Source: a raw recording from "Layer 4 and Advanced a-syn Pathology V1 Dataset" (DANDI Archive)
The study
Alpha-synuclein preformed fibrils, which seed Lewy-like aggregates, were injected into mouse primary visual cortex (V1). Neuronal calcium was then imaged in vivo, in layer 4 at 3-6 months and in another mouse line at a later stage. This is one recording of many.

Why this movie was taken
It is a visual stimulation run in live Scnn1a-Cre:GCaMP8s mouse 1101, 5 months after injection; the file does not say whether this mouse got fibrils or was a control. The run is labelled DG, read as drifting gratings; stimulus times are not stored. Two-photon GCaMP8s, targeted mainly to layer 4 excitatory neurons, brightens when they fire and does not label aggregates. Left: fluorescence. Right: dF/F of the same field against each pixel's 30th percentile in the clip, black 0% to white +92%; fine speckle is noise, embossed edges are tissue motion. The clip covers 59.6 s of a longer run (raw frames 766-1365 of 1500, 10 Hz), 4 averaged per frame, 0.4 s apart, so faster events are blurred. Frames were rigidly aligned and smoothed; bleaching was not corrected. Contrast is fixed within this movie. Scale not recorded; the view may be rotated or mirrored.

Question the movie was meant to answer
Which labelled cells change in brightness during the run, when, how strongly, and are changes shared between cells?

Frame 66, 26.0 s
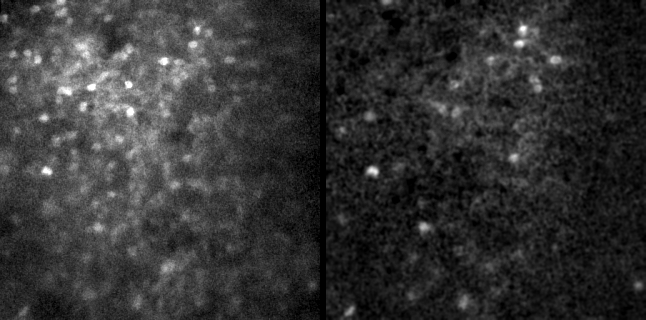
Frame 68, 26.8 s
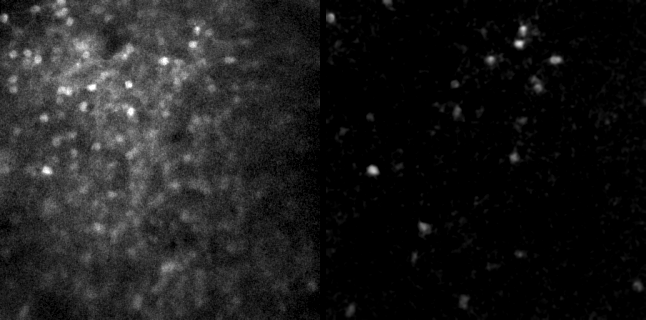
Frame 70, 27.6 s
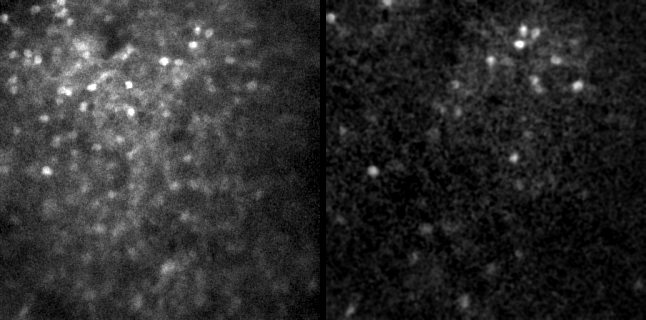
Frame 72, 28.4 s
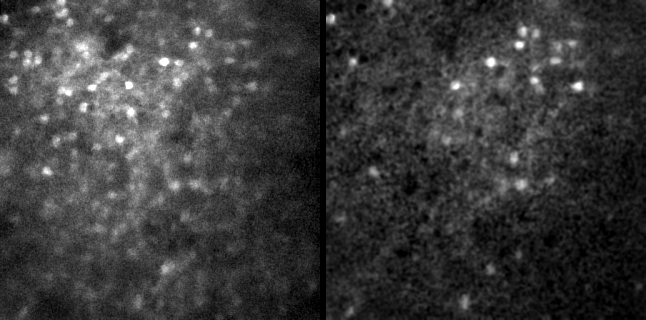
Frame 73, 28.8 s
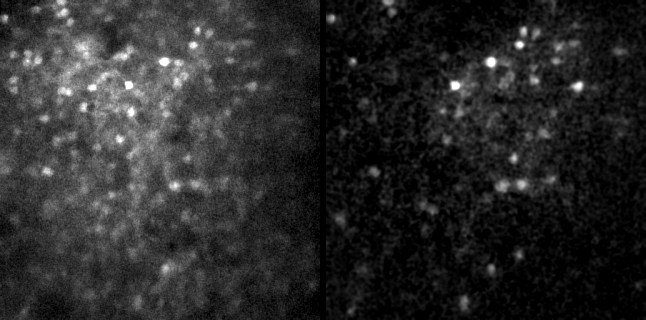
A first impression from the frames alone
The same three neighbouring neurons reactivate about 28 s later with their ranking inverted. Seen: by position across sheets, the third soma beside the upper pair at 54-58 s is the stronger member of the bright pair at 26-30 s. The pair at 54-58 s consists of the other early member plus a neighbour that was already raised by 27.6 s. Early on the third soma leads; later it is the weakest. Inference: neighbouring cells may be co-recruited as a unit with stimulus-dependent weights, for example shared input but different preferred directions. A plain focus change is unlikely to alternate cells this close together, although they may lie at slightly different depths. The notes link one cell between the episodes but not the swap.

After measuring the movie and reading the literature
Three neighbouring neurons fire together twice, reordered
Three neighbouring neurons in mouse visual cortex brightened in two episodes about 28 seconds apart, and the cell that was strongest on average the first time was the weakest the second time; why is untested, because the stimulus times are missing.

The test that would settle the cause, aligning the cells to grating direction over all 1500 frames, cannot be run: stimulus times and raw frames are missing. What follows is one triplet, two episodes, one movie.

Seen. Three adjacent neurons brightened twice, about 28 s apart. In the first episode (frames 66-82) mean dF/F was T 0.76, U 0.55, N 0.36; in the second (135-147) U 0.84, N 0.57, T 0.38. T/U fell from 1.40 to 0.45 in essentially the same way in 9 of 9 ROI and neuropil settings. The same somata are involved. The order is reshuffled rather than inverted, and T's lead grows within the first episode after a nearly equal start.

Could processing make this? Four-frame averaging blurs onsets, so timing is good to about 0.4 s, but cannot swap two cells' strengths over 13-17 frames. Clipping works against the swap. The 30th-percentile baseline is shared by both episodes, so it scales a cell equally in each. Excerpting hides any other episodes. Focus drift is unlikely: among 20 steady somata nearby no pair changed by more than 0.22 log units, against 0.42 for T and U; small depth movement is not excluded, since steady contrast shifted by 9%.

Not established: recruitment as a unit. U and T are coupled (rises correlate 0.66 without the first shared onset), but N is loose (0.15 with U, 0.31 with T), starts up to 2 s earlier in the second episode, and rises alone at frames 80 and 89. The first onset involves 15 of 115 cells across the field. At the triplet's spacing, correlation in this movie is no higher than for shuffled positions (p=0.32). Rank swaps also occur between distant pairs, 29 of 224. It is the only compact repeat triplet, 1 of 42 here (p=0.0065) and 0 in 5 other movies, but it was picked before testing and p ranges from 0.002 to 0.19 with settings.

My explanation is overlapping but unequal responsiveness to different parts of the run (about 65%, inferred); variable gain to one repeated stimulus is the main rival (about 25%). Preferred direction is untested.

The nearest paper I opened, PMC4974656, already shows that mouse V1 neighbours have weakly similar, diverse tuning; PMC5078743 extends this to layer 4. No paper for this dataset was found and the record is silent. Only an example is new. Nothing here bears on pathology.

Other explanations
1. Variable gain or adaptation to the same stimulus (about 25%): two episodes cannot separate this from tuning, and T overtaking U inside episode A fits it.
2. Axial focus change as the cause of the swap (about 4%): quiet texture correlates 0.964 between episodes, mean lateral shift at most 0.1 px in the episodes. Among 20 steady somata within 70 px, total-brightness ratio changes between the episodes differ by at most 0.22 log units in any pair; T versus U differs by 0.42. Against me: steady-soma contrast changed by a median 9% (10-90% 0.73-1.24), so small depth movement is possible; no z-stack.
3. Crosstalk or different cells (about 3%): fixed, separate peaks. NMF did not separate U and T cleanly.
4. Chance co-activity of three unrelated cells: not exclusive of the main account. Compact repeat triplet 1 seen, 0.007 expected, p=0.0065, but noticed first and tested after; over 12 settings p runs from 0.002 to 0.19.
5. Fibril pathology: untestable, injection status unknown and aggregates not labelled.

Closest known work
Nearest: PMC4974656 (Ringach 2016, passages opened): nearby mouse V1 pyramidal cells have weakly similar tuning (length constant about 40 um) amid large diversity. Same: neighbours can respond together yet differ. Differs: population statistics with known stimuli in L2/3. What is left as new is only one example in L4 without stimulus times.
PMC5078743 (Kondo et al. 2016, passages opened): weak orientation clustering in minicolumns, in L4 too, with many of mixed preference; vertical axis, known stimuli.
PMC7092962 (passages opened): about 90% of L4 cells respond to gratings; no neighbour ranking.
PMC8397750 (passages opened): activity episodes of a V1 neuron change gain independently; across weeks, movies.
PMC8643497 (passages opened): fibril-seeded mice, raised correlation during whisking in S1; no local ranking.
PMC4534383 (not opened, abstract): shared gain and offset affect neurons unequally.

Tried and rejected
Near-neighbour excess correlation: over 7-20 px it is significant in 4 of 6 movies, but split by distance the excess in this movie lies only at 7-12 px (p=0.001), where somata can overlap optically or one cell be split; at 12-20 px it is p=0.32 here, below 0.05 in 3 others, 0.11 in one, untestable in one. So I dropped it as support.
NMF demixing merged U and T; fixed ROIs used. Stimulus period: brightness peaks at 4.0 s in four other movies but not here (5.0 s, 8% of power); onsets not locked at 4 s (amplitude 0.01, null 95% 0.27); a 2.18 s onset peak here (0.39 vs null 0.37) was marginal and not shared by other movies.
Rank swaps above 1.3x each way: 3 of 7 near pairs and 29 of 224 far pairs here; 1 of 14 and 32 of 358 in the 3-month run of the same mouse: swapping is not special to neighbours.
A placement test (p=0.0004) used windows chosen from these cells and is discarded. Matching the same mouse's other runs failed.

